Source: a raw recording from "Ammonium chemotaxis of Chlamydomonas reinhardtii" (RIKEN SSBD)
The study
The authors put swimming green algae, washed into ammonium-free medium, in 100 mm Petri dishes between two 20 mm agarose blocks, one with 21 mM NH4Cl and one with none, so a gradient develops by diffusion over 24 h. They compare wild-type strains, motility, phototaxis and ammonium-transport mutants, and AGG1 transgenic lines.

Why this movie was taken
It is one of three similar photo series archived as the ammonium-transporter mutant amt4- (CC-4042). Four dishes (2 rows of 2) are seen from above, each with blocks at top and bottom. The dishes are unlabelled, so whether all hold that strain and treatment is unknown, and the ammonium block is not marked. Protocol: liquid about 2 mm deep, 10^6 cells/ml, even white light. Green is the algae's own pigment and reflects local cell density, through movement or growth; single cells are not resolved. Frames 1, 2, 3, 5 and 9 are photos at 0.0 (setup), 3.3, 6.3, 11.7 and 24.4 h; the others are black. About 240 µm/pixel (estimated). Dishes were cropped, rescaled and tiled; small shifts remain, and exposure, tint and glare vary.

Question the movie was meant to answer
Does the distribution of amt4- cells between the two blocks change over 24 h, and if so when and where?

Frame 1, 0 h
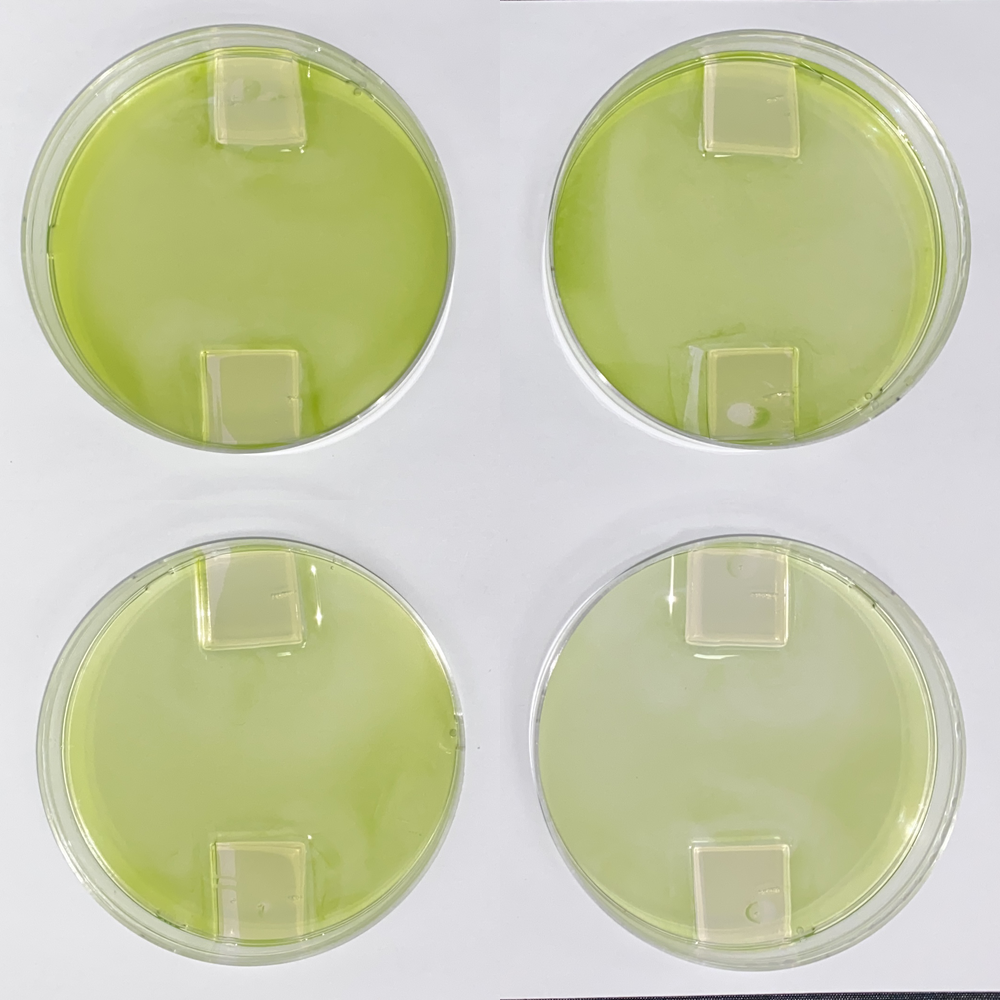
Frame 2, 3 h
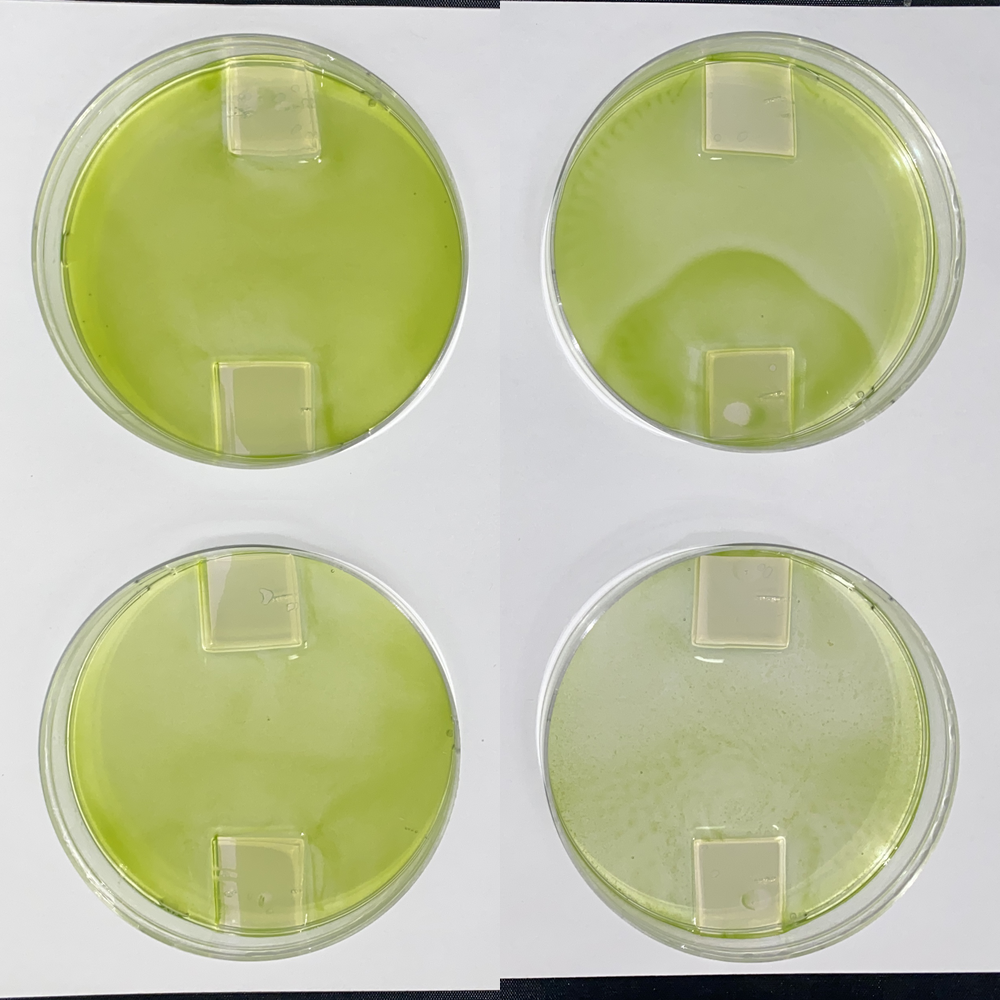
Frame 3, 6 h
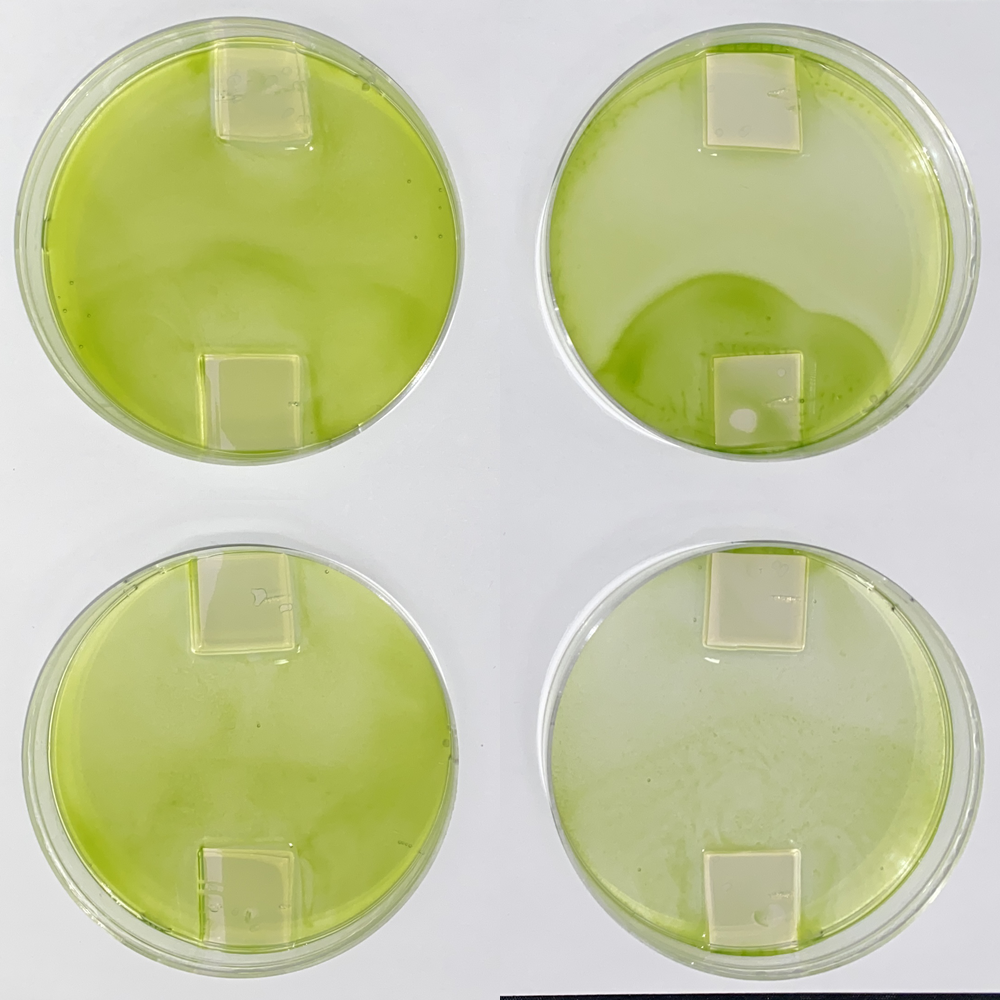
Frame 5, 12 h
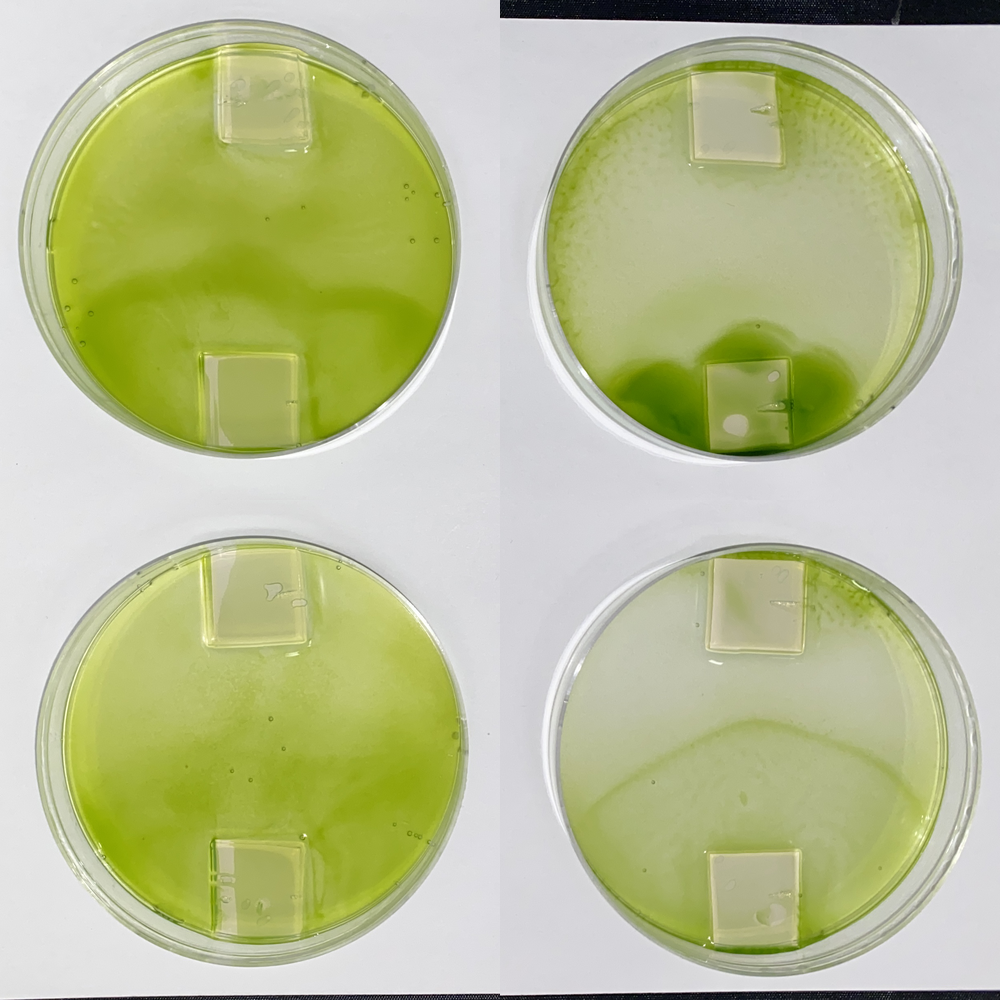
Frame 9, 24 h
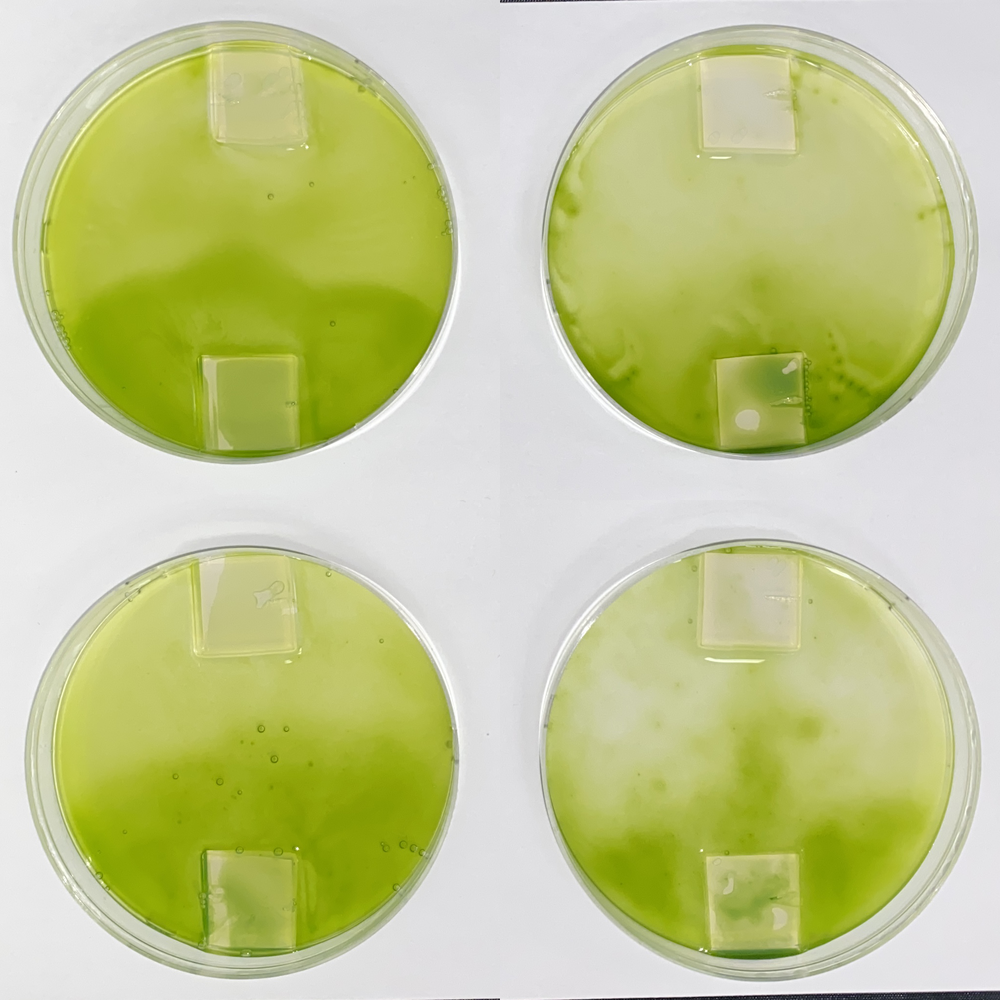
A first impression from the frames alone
Fronts are scalloped into lobes beside the block faces rather than smoothly rounded. Seen: the upper-right dome gains a second shoulder by 6.3 h and splits into three lobes by 11.7 h, one beside each exposed block face, with cusps near the block corners. The upper-left front, 25 mm out, also has a central bump with two side wings. Known: diffusion over distances larger than the block smooths its corners, so cusps are not expected from diffusion alone. Inference: flow may shape the field. A slightly denser NH4Cl solution could leave each face as a thin gravity current, or dense cell layers could sink and drive rolls. This would also explain a front 24 mm out after only 3.3 h.

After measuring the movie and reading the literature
Algae gather in lobed pools, not round ones
In 7 of 9 measured dishes, swimming algae near the block that presumably releases ammonium gathered in pools with clearly notched edges, a shape that simple diffusion from a square block did not produce in a model; the cause, whether liquid flow, the cells themselves or the setup, was not tested.

What was not tested comes first: no tracer, immotile-cell or flow-suppressed control is available here, so flow, the proposed cause, was never seen.

What is seen is a notched edge to the algal pool around the lower block, presumably the ammonium source. Of 12 dishes in three movies, nine were measured and seven have a notch deeper than the 2.3 mm that contour jitter can produce. In the main movie's upper-right dish a shallow dome gains a notch of 6-7.6 mm by 6.3 h and, by eye, becomes three petals by 11.7 h, one against each exposed face. The upper-left dish keeps a notch of about 5 mm from 11.7 to 24.4 h. The lower-right arc is smooth (0.4 mm).

The first reader's placement is only partly right. The deepest notch is near a block corner in three of the seven dishes and near the block midline, opposite the front face, in four. Nor do the lobes behave uniformly: one notch deepens early, one becomes shallower, two persist to 24 h, and most others blur.

The reader's argument that diffusion alone should not do this holds in a simple model: contours around a 20 mm block had notches of 0.28 mm or less. The proposed remedy is weaker. Smooth buoyant spreading in a thin layer, the simplest form of a gravity current from each face, also gave 0.34 mm or less, and it cannot place notches opposite a face. Persistence does not settle the matter: a ripple in dissolved ammonium should fade within hours, but cells that have settled would keep it, and smudges elsewhere in one such dish look fixed over 12 h. A front 24 mm out at 3.3 h is compatible with diffusion of a few micromolar.

I still think dish-specific circulation the likeliest single cause, at a little under even odds. Bioconvection-like textures are visible, dense Chlamydomonas regions drive rolls without a threshold, and the source paper's dye spread about 32 times too fast, which its authors attributed to image analysis. Coherent or settled pools, setup stirring and uneven light remain open.

The source-paper text I read does not describe front shape, and its index would miss it. Its Supplementary Fig. S7 probably shows similar photos, which I could not view. E. coli fronts smooth ripples, in a different system. I found no report of the lobes, in a limited search. Beads in the liquid, and the assay repeated in a thin gel or with immotile cells, would decide.

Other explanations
Cells form coherent pools that settle, stick or signal, leaving a frozen lobed edge (about 25%). For: the paper argues for collective migration; two upper-left pools barely change over 12 h; smudges look fixed. Against: no known rule there gives lobes; E. coli fronts smooth ripples.
Setup history, i.e. placing blocks or pouring (about 15%). For: swirls at setup in other2 UL; notch position varies by dish. Against: dissolved ripples should fade in hours, unless cells keep the record.
Uneven light, tilt or meniscus (about 10%). For: all 3 secure corner notches are deepest on the right. Against: 4 of 7 notches are near the midline. Not tested.
One smooth gravity current per face (about 5%). Against: model notches at most 0.34 mm; wrong place in 4 of 7.
Image processing: the dishes were cropped, rescaled and tiled, and each photo looks down through the whole liquid depth. Smooth rescaling cannot cut a local notch, and the smooth-arc dish passes the same pipeline. But looking through depth can superimpose layers, and threshold choice affects depth (other thresholds were not tried). Large notches are visible by eye.

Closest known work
Nearest: PMC10319813 (opened), the same assay. It reports gathering near the dish centre then migration to the source. Left as new: the lobed front shape, with counts, and the remark that the dye anomaly could reflect stirring.
PMC13014229 (passages opened): light-gathered C. reinhardtii drives rolls carrying beads over millimetres; flow from lateral density gradients has no threshold. Differs: light cue, 0.31 mm chamber, 3e7 cells/ml.
PMC8903832 (passages opened): E. coli chemotactic fronts in a gel-like medium smooth ripples; self-generated gradient, different system.
PMC11621555 (passages opened): lane assay called flow-free, dye D 7.5e-5 cm2/s; no lobes in passages read.
PMC12806025, PMC10063821 (listings only): bioconvection in bacteria and Euglena.

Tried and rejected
First front tracker failed in pale dishes and near blocks; replaced by outermost threshold crossing. A check returned nothing; rerun on a coarser grid, which stopped at the synthetic control, done in a check. Rejected: 'one lobe per face' as a rule; 'a front 24 mm out at 3.3 h needs flow'; and my own earlier step that lasting notches must be actively maintained. Not done: varied thresholds, the three lower-left dishes, a registered test of whether texture is fixed from 12 to 24 h. A check was refused by the search limit, so fluid-mechanics literature is lightly covered.

